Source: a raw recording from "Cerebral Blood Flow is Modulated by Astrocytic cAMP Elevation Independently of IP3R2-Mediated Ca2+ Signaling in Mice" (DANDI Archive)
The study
The authors ask whether a rise in cAMP in astrocytes, the cells that wrap brain vessels, changes vessel diameter, and whether this needs calcium release through IP3R2. In test mice, astrocytes carry bPAC, a bacterial enzyme that makes cAMP under blue light; controls, IP3R2 knockouts, startle and whisker stimulation are comparisons.

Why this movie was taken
One of many recordings, from the control group for the bPAC mice. Male, 11 weeks, ketamine-xylazine anaesthesia; the file metadata lists an Itpr2 strain, so the exact genotype is unsure. Somatosensory cortex from above, one-photon macroscope. Albumin-mScarlet labels plasma, so surface vessels are bright. Left: fluorescence. Right: smoothed change from the first 18 s, -5% black to +5% white, mid-grey none. Bright lines on both walls mean widening, dark lines narrowing, one of each movement. Blue light at 18.9-19.1 s; its leak may dim all vessels briefly. Clip 0-119.2 s, 150 frames, each averaging 4 raw frames (about 0.8 s), so the pulse is shorter than one frame. Sideways shifts and broad brightness changes were corrected. Scale not recorded.

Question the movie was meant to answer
Does vessel diameter or brightness change after a 200 ms blue-light pulse in a control mouse, and if so where and when?

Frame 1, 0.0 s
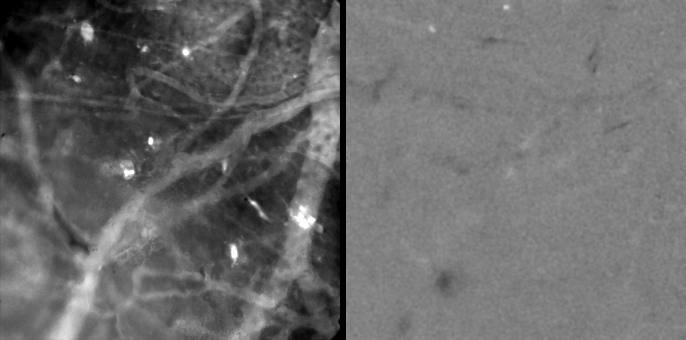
This is the surface circulation of the somatosensory cortex. Pial arteries feed penetrating arterioles, and veins drain the tissue. Albumin-mScarlet fills the plasma, so the signal outlines each lumen, while the vessel walls and astrocytes stay unseen. Arterial smooth muscle sets diameter by contracting or relaxing, and astrocyte endfeet, which wrap vessels within the cortex, can influence that tone. The study asks whether astrocytic cAMP does so through IP3R2-dependent calcium release. This animal belongs to the control group, so the 200 ms blue pulse tests what light and spontaneous vessel activity do without the bPAC drive, although its genotype is uncertain.

The vessels are perfused with labelled plasma and close to their resting state. A broad trunk, probably a vein, runs down one side, and a long branching vessel runs on across its upper end, its outline unbroken, so it appears to cross the trunk rather than join it; identity can't be settled without flow direction. The change map is mostly neutral, but short dark lines lie along the slender upper vessel and one edge of the long vessel. They mark slightly less albumin signal than the 18 s average, from spontaneous changes in tone or in red-cell content. A dark spot beside the lower part of the long vessel marks less plasma signal there than the average to come. All of this precedes the light, so it is baseline variability.

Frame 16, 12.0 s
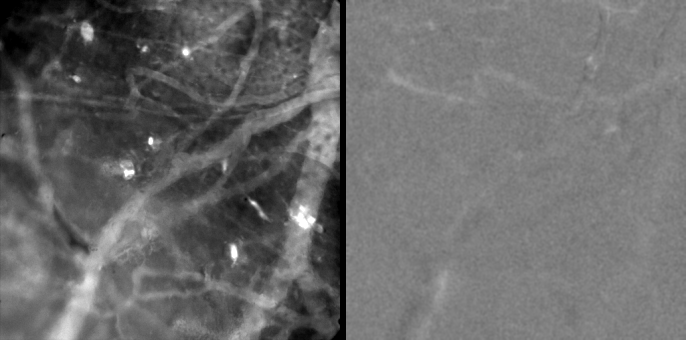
Before any light arrives, the slender surface vessels are already fluctuating. Those in the upper field began with slightly less albumin signal than average. By about 8 s they carried more, including the looped branch and the thin vessel beside the long one, and some of this gain persists at 12 s, while the vessel joining from above has dropped back to a mix of faint bright and dark lines. A slow relaxation of smooth muscle, as in spontaneous vasomotion, could produce this, but less than a full cycle has been seen. Most traces are single bands rather than paired walls, and some had a dark partner on one side at 8 s, so plasma content or residual movement could contribute.

At 6.4-7.2 s a curved vessel at the top margin dims slightly while a thin vessel below it and a compact bright body gain signal; this reverses within about 2 s. Opposite signs in neighbours suggest a small surface movement or focus change rather than a shared tone change.

The dark spot noted earlier gains signal steadily, from about 0.9% below the baseline average at the start to 0.5% above it at 12 s. A smooth rise favours plasma slowly filling or collecting there over passing streams of red cells. These changes set the background for judging the pulse.

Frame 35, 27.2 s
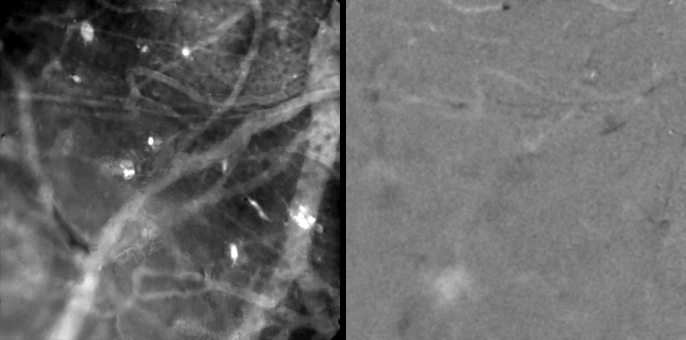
The 200 ms blue pulse falls within this interval, and the large surface vessels keep their calibre in the 8 s after it. Neither the long branching vessel nor the presumed vein shows matched lines on both walls, and their measured widths stay within about 1.5% of baseline, so no coordinated relaxation or contraction is evident.

Small vessels at the top do change straight after the pulse. From 19.2 to 21.6 s a curved vessel at the margin loses up to about 2.5% of its signal while thin vessels below it and a compact bright body gain, and by 22.4 s the curved vessel is back to baseline. The timing means a light effect can't be excluded. But the onset within one 0.8 s frame, the opposite signs in neighbours, and a weaker version at 6.4-7.2 s fit a brief surface movement or focus change better than smooth-muscle relaxation.

The slender vessels keep fluctuating. The thin vessel crossing the upper field carried extra albumin signal before the pulse, and by 22.4 s some segments are darker. The slender vessel left of the long one had been losing signal since about 15 s and is low at 20-24 s, so light did not start that fall.

Beside the lower long vessel, the streak seen at 12 s has become a rounded patch that keeps growing. It was present by 16.8 s, so light did not start it either; plasma filling out-of-focus vessels or albumin leakage could explain it.

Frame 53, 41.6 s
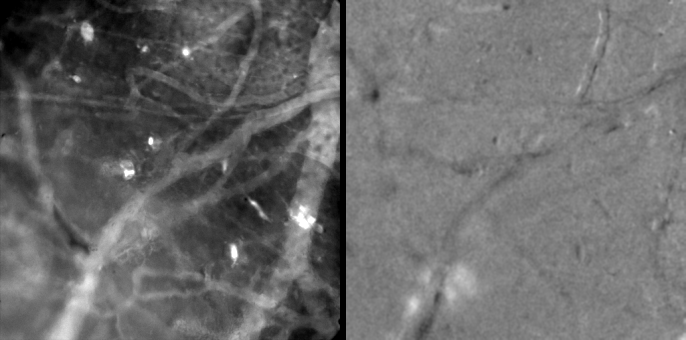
The long vessel twice loses albumin signal along a continuous band, at 30.4 s and again at 41.6 s, each time for a single 0.8 s frame's worth of blood flow as far as the interval shows: the first band has gone by the next frame. The band is single rather than matched on both walls, running inside the lumen and, lower down, toward one edge. At both moments the vessel joining from above brightens along one wall and darkens along the other, the mark of sideways movement, and the tissue around the long vessel is displaced by the same small amount and in the same direction. A brief shift or tilt of the brain, perhaps with breathing, therefore explains the bands better than constriction. Between them the large vessels show no matched widening or narrowing, about 11-22 s after the pulse.

Smaller fluctuations continue: the slender vessel left of the long one carries less signal at 29.6-34.4 s, recovers partly, then dims again, while a spot on the long vessel's upper margin brightens at 32.0 s and is gone by 41.6 s. The blurred patch keeps brightening, and a second one, faint from 36.8 s, strengthens on the other side of the dark band. Such late, scattered timing argues against one light-triggered response.

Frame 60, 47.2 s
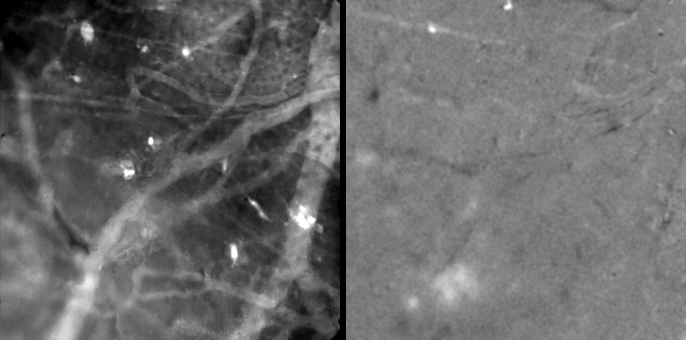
The long vessel recovers its albumin signal within one 0.8 s step: the dark band present at 41.6 s is almost gone by 42.4 s, as are most of the opposed lines on the vessel joining from above. The band at 30.4 s was equally brief. Smooth muscle rarely constricts and relaxes a whole surface vessel this quickly and together with its neighbour, so the repeat strengthens the case for a brief shift or tilt of the brain over constriction.

The large vessels then show no sustained calibre change through 47.2 s, about 28 s after the pulse. The slender vessel left of the long one stays slightly low in signal, waxing and waning.

At 46.4-47.2 s the small vessels at the top repeat the pattern seen just after the pulse: the curved vessel at the margin darkens while the thin vessels and the compact bright body near it brighten, and fine bright and dark lines appear near the upper junction. No light is given now, so this change does not need light, which makes movement of the surface or focus a better explanation for the post-pulse version too.

The blurred patches persist; another emerges from 42.4 s at the far side of the field, probably from out-of-focus plasma or slow tissue-depth changes.

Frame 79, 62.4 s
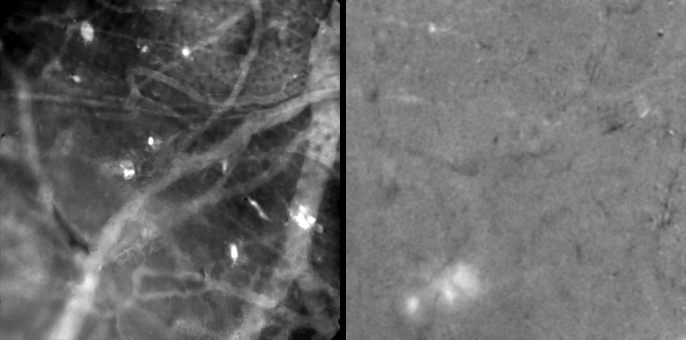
One slender vessel, left of the long branching one, goes through a slow dip in plasma signal while the large vessels hold their calibre, now about 43 s after the pulse. Its dark trace deepens from 49.6 s, is strong at 52-57.6 s and weakens by 62.4 s. The gradual course along a continuous vessel fits spontaneous constriction and relaxation of smooth muscle better than the abrupt shift at 41.6 s. Its walls can't be resolved separately, though, so more red cells displacing labelled plasma could look the same. This is the deepest of several dips since about 20 s, with no clear link to the light.

The pattern at the top returns twice, at about 56-57 s and again near 61.6 s: the curved vessel at the margin loses about 2% of its signal while its thin neighbours and the bright body gain, and each time it reverses within 1-3 s. Such repeats without light point to recurring small movements in depth. The looped branch also darkens along one limb and brightens along the other at 54.4 s, then more faintly at 60.0 s, from movement or unequal red-cell content.

The main blurred patch by the lower long vessel keeps brightening and spreading at a steady pace, which suits plasma slowly filling or leaking into that spot better than a passing stream. The far-side patch has faded.

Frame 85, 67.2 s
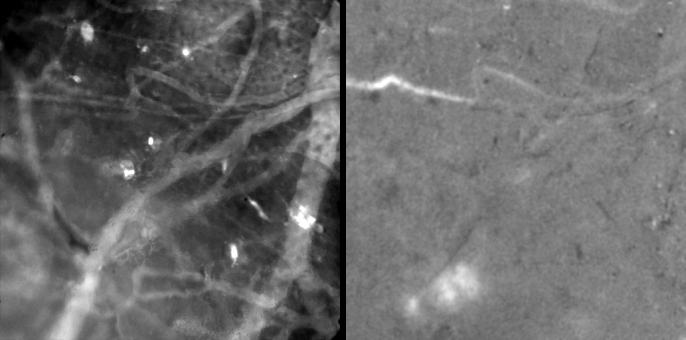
A slender surface vessel in the upper field rapidly fills with more albumin signal, about 48 s after the pulse. It is barely raised at 64.8-65.6 s, clear by 66.4 s and strong by 67.2 s, when the gain stops sharply where the vessel meets the looped branch. One limb of that branch brightens more clearly only at 67.2 s, as if the change passes on to a connected vessel. The absence of a matching dark edge argues against sideways movement.

This confinement to connected segments fits plasma-rich, red-cell-poor blood being routed into the vessel, perhaps after flow redistributes at a junction. Widening of the small lumen could look the same, since its walls aren't resolved. The long delay and single path make a direct light effect unlikely.

The large vessels show only faint, mixed edge lines, without sustained calibre change. The dimmed vessel left of the long one is close to baseline, completing its slow dip, and the lower blurred patches persist.

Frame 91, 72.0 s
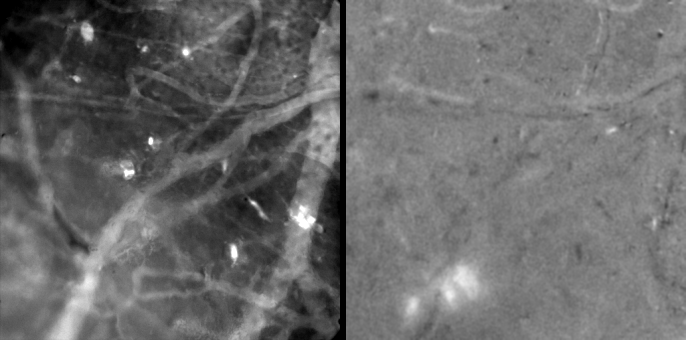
A plasma-rich stretch of blood appears to pass through the slender upper vessel and clear within about 5 s. Its albumin gain holds near maximum from 68.0 to 70.4 s, weakens at 71.2 s and has almost gone by 72.0 s. From 68.0 s a fainter gain extends through one limb of the looped branch toward the upper junction. At 72.0 s the slender vessel has cleared far from the loop but still holds a trace near it, and some gain remains farther along. That order suggests flow toward the junction, and the weaker signal there fits dilution by blood from other branches, as in a converging venule.

Such fast clearance strengthens the case for fewer red cells over widening. A neighbouring parallel vessel dims from 69.6 s, perhaps because red cells were partitioned unequally upstream.

The large vessels show no sustained calibre change. Opposed lines on the vessel joining from above at 72.0 s suggest a small shift.

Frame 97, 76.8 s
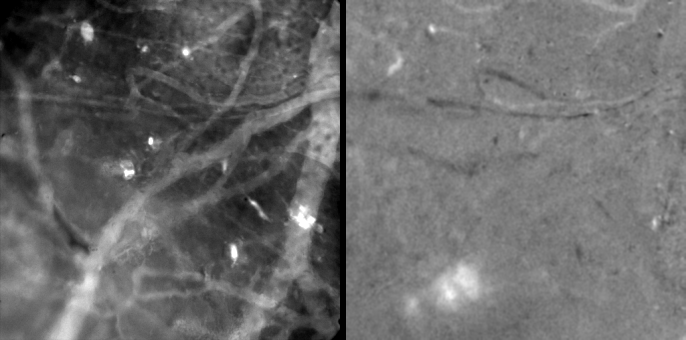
Blood in the slender upper vessels keeps redistributing, now about 58 s after the pulse. The plasma-rich stretch has cleared completely by 73.6 s. The parallel vessel beside it, already slightly dim, then loses more albumin signal: its dark trace strengthens from 75.2 s and by 76.8 s runs continuously toward the upper junction. The looped branch splits, one limb darkening by 76.0-76.8 s while the other gains signal along the path to the junction. Opposite changes in connected branches fit red cells being shared unequally, each displacing plasma, although local narrowing and widening or slight movement could look similar.

Elsewhere, a short vessel in the upper field brightens from 74.4 s and peaks near 76.0 s, and a branching vessel at the top gains signal from about 75.2 s. The vessel left of the long one dims again, so its earlier dip was not a single event; recurrence would suit vasomotion or fluctuating red-cell content.

The large vessels still show no sustained calibre change. The smaller lower patch fades while the larger persists.

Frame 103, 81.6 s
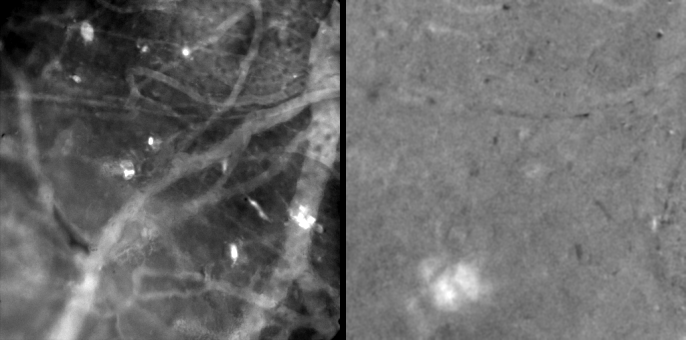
The slender vessels return toward their resting plasma content, ending the redistribution seen at 76.8 s. The looped branch's opposed changes fade together by 78.4 s, as expected if red cells are again shared more evenly between its limbs. The parallel vessel stays dim through 78.4 s, then loses most of its deficit along the part farthest from the junction within one 0.8 s step, leaving a thin dark stretch toward the upper junction through 81.6 s. Passing red-cell-rich blood could clear this way, but the lingering trace barely advances.

At almost the same moment a new lobe of the lower blurred patch appears on the opposite side of the long vessel, rising from 0.4% to 1.5% between 76.8 and 78.4 s, while the small patch beside it keeps fading. A lobe that appears this fast, after a minute of gradual growth, suggests that part of the change is a slight tissue or focus shift; such a shift may also have ended the loop's opposed lines.

The short upper vessel loses its extra signal by about 80 s. The vessel left of the long one also recovers to near baseline, ending a dip shallower and briefer than the one at 50-58 s.

The large vessels still hold their calibre about 62 s after the pulse.

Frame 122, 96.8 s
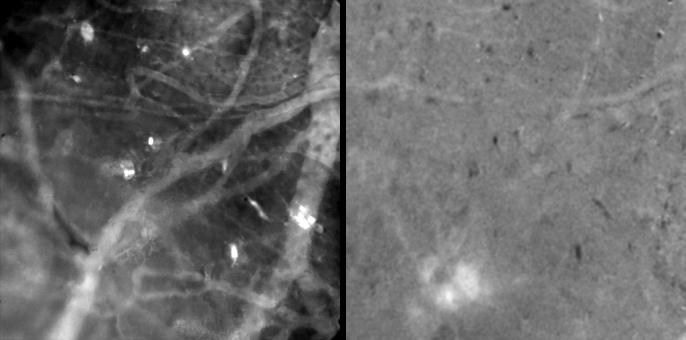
The slender vessels go through another redistribution of plasma, while the large vessels still show no matched widening or narrowing about 78 s after the pulse. The path toward the upper junction gains albumin signal at 90.4-92.0 s, weakens by 93.6 s and is bright again at 96.8 s. The short upper vessel that peaked near 76 s fills again, less strongly, and peaks at 92.8 s. The vessel joining from above carries an intermittent bright trace from 84.0 s, clearer by 94.4-96.8 s. Fluctuating red-cell content could produce these changes, although local widening of unresolved lumens could too.

The thin dark stretch near the junction persists until about 94 s and runs beside a bright line at 92.0 s, so slight displacement fits at least as well as red-cell-rich blood. By 96.8 s only a short piece remains.

The larger blurred patch stops growing: its lower lobe has held near 2.8% above baseline since about 81 s. Between the lobes, however, signal has been falling since about 90 s and a darker gap has opened by 96.8 s. Faint streaks fan out beside the lower long vessel from about 93.6 s. A plateau with a local loss inside it suggests a small tissue shift, depth change or redistribution of plasma rather than a vascular response to light.

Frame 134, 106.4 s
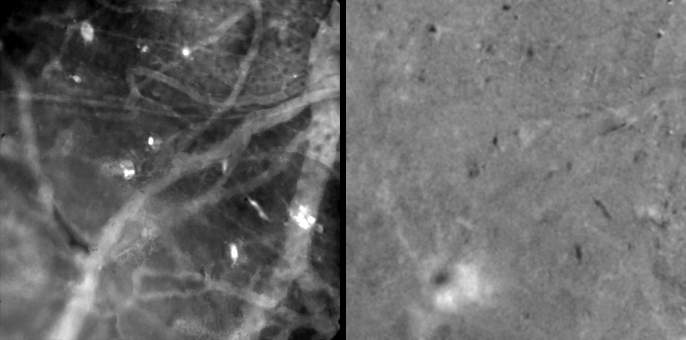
A second plasma-rich stretch of blood appears to pass along the same slender upper vessel as at 67-72 s, so that earlier passage was not a one-off. The albumin gain, faint at 96.8 s, is strong by 98.4 s, then clears far from the looped branch first while lingering near it at 100.0 s. One limb of the loop, already slightly raised, peaks at 100.0 s as the feeding vessel fades, stays raised at 101.6 s and is nearly neutral by 104.8 s. The order of clearing again suggests flow toward the upper junction, although this time the gain began almost together along the vessel. The parallel vessel dims slightly at 98.4-100.0 s, which suits unequal sharing of red cells, although widening of the small lumen remains possible.

The large vessels show no sustained, matched wall change about 87 s after the pulse. At 100.8 s a dark streak returns inside the long vessel for one frame, with opposed lines on the vessel joining from above, as at 30.4 and 41.6 s: another brief brain movement. At 104.0-104.8 s the curved vessel at the top margin again darkens by about 2% while its thin neighbour brightens, reversing by 105.6 s, the same pattern as just after the pulse. Within the lower blurred patch, the gap darkens below baseline and the upper lobe fades, while the main lobe persists; a depth shift or local plasma loss could explain this.

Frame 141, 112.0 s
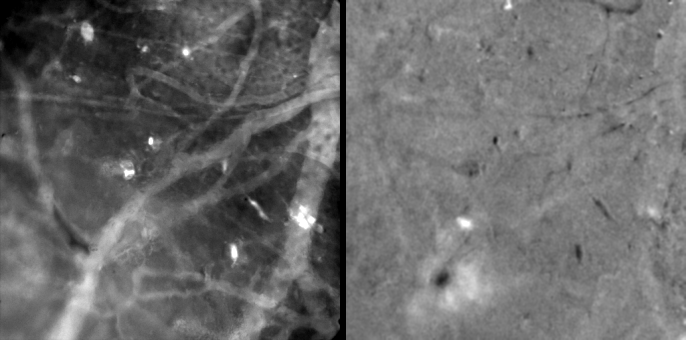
Albumin signal builds up at one fixed point on the lower long vessel while the large lumens keep their calibre, about 93 s after the pulse. The spot is faint at 106.4 s, clear by 108.8 s and strong by 110.4-112.0 s, without travelling downstream as a passing plasma-rich stretch would. A small plasma stream entering from a side branch could collect there, or a thin overlying vessel could be filling or coming into focus, or albumin could be leaking. It lacks a matching bright line on the opposite wall, so it isn't evidence of dilation.

Nearby, the main blurred lobe dims and the dark gap beside it deepens, extending as a thin dark line along the vessel margin. These linked changes suggest slow local tissue movement or altered plasma content.

The slender path into the upper junction darkens from 107.2 s and stays low, with a lighter moment at 112.0 s; passing red-cell-rich blood, brief narrowing or slight displacement could explain it. The curved vessel at the top margin loses about 2.5% of its signal at 109.6-111.2 s and is recovering at 112.0 s, a longer repeat of the change seen at 19-22, 47, 57, 62 and 104 s. Repeats this irregular, mostly without light, suit recurring movement of the surface or focus better than narrowing.

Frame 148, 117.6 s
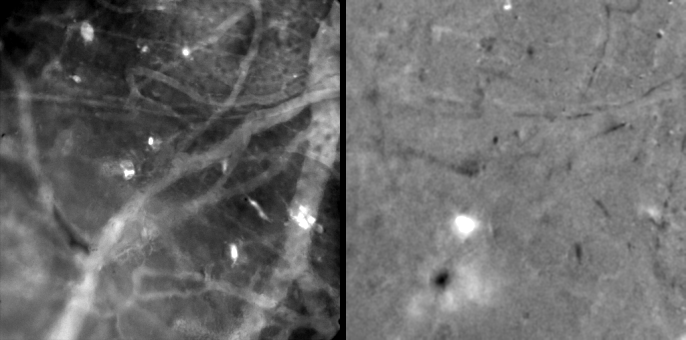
Labelled plasma keeps accumulating at the fixed point over the lower long vessel, about 98 s after the pulse. The spot grows steadily from 112.0 to 117.6 s into a larger, rounded signal with a soft rim, without moving downstream. Flowing blood should sweep away a simple pool, so my suggestion of a side stream collecting there now looks weaker. Slow filling or focusing of a small overlying vessel remains possible, as does local albumin leakage, but no source or vessel wall is resolved.

The nearby dark gap instead fades at 113.6 s, deepens by 115.2 s and fluctuates again. Several vessel-edge lines also weaken at 113.6 s, so slight movement or focus change probably contributes to those signals, but explains the spot's steady growth less well.

The slender vessel left of the long one loses plasma signal again, most clearly by 116.8-117.6 s, consistent with recurring vasomotion or red-cell fluctuations. The large vessels still show no sustained, matched wall change.

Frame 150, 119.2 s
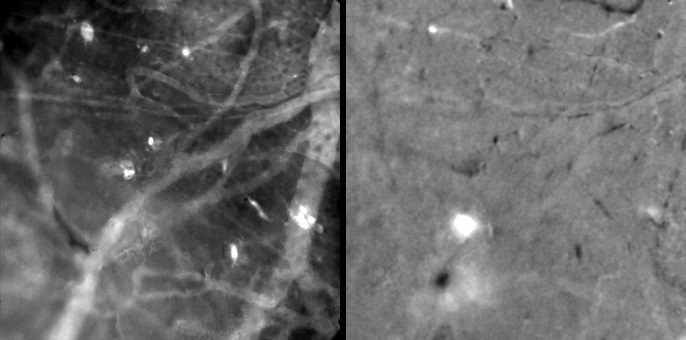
The large vessels finish the recording without a sustained, matched widening or narrowing, about 100 s after the pulse: most measured widths end within about 1.5% of baseline, so this control gives no clear evidence that light alone changes their calibre. Between 118.4 and 119.2 s the curved vessel at the top again loses albumin signal while a thin vessel just below gains it and the compact bright body on another thin upper vessel brightens. This is nearly the pattern seen just after the pulse, and its return so late, as in several earlier episodes, fits recurring small movements of the surface or focus better than a common change in smooth-muscle tone.

The slender vessel left of the long one starts to recover along its far part, while the end near the long vessel stays dim, so its latest dip, about as deep as the one at 52-57 s, is only partly over.

The fixed plasma spot holds its place and is still growing, its area about 15% larger than at 117.6 s and its centre roughly 13% brighter than baseline. Growth that continues for over 12 s without drifting downstream suits slow leakage or a small vessel filling or coming into focus; these remain unresolved. Its onset about 87 s after the pulse makes a direct light effect unlikely. The dark gap beside it persists.

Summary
Pial arteries feed the cortex and veins drain it. Arterial smooth muscle sets calibre, astrocyte endfeet can influence tone deeper in the tissue, and albumin-mScarlet marks the plasma inside each lumen. In this control mouse the large vessels showed no coordinated calibre change, with most measured widths staying within about 1.5% of baseline. Small vessels were already fluctuating before the pulse at about 19 s and continued afterwards. At 19.2-21.6 s a curved vessel at the top margin dimmed while its thin neighbours brightened; the same pattern was faint at 6.4-7.2 s and returned near 47, 57, 62, 104, 110, 116 and 119 s. Dark bands inside the long vessel at 30.4 and 41.6 s each lasted one frame, with opposed lines on a neighbour, which fits brain movement better than constriction. The slender vessel left of the long one dipped repeatedly, most deeply at about 52-57 s and 117-119 s. Plasma-rich stretches probably passed along an upper vessel at 66-72 s and 98-100 s. A blurred patch beside the lower long vessel grew steadily from before the pulse until about 80-100 s, depending on the lobe, then partly faded around a deepening dark gap. A separate fixed spot appeared at about 106 s and was still growing at 119.2 s.

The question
The movie answers partly. The large vessels show no sustained, matched wall lines at 22-27 s or later, so there is no clear light-triggered diameter change. Such a change should be visible: in another control recording from the same mouse, with the same pulse, a large vessel widened by about 1.5% and peaked 1-2 s after the light. Blue light alone can relax arteriolar smooth muscle in mice without light-sensitive proteins, above an energy threshold (PMC5290324), so a control can in principle respond. Brightness did change locally here. The only change timed to the pulse was the top-margin pattern, and its faint version before the light and repeats long after it argue against a specific light response. The other changes, in small vessels, the lower patch and the late spot, came at scattered times. A weak effect remains possible: frame averaging could hide a very brief change, small lumens are unresolved, and only 18 s of baseline precedes one pulse. One mouse of uncertain genotype cannot settle the matter for the control group.

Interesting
1. The fixed plasma spot over the lower long vessel grew from about 106 s without moving downstream, to roughly 13% above baseline at its centre. In another recording of this same field the site is bright from the first frame; if that recording came later, the signal lasted. Albumin leakage, a filling side vessel or a focus change could explain it. Confidence is high that the signal rose, low about its cause. Two-photon stacks with a second, larger plasma dye would separate these.

2. The same slender upper vessel gained and lost albumin signal twice, about 30 s apart, while a parallel vessel dimmed. In the first passage the gain reached the vessel's far end about 0.6 s before the end at the loop, and in both it cleared in that order, so blood probably flows toward the upper junction. Unequal sharing of red cells at a branch point could explain this; I hold it with moderate confidence, since widening is not excluded. Line scans of labelled red cells would measure flux, direction and diameter together.

3. The pattern at the top margin happened to follow the pulse but recurred at least seven times without it. Confidence is high that it recurs, moderate that it is movement or focus rather than vascular. Recording breathing, heartbeat and focus alongside repeated pulses and no-light trials would test it.

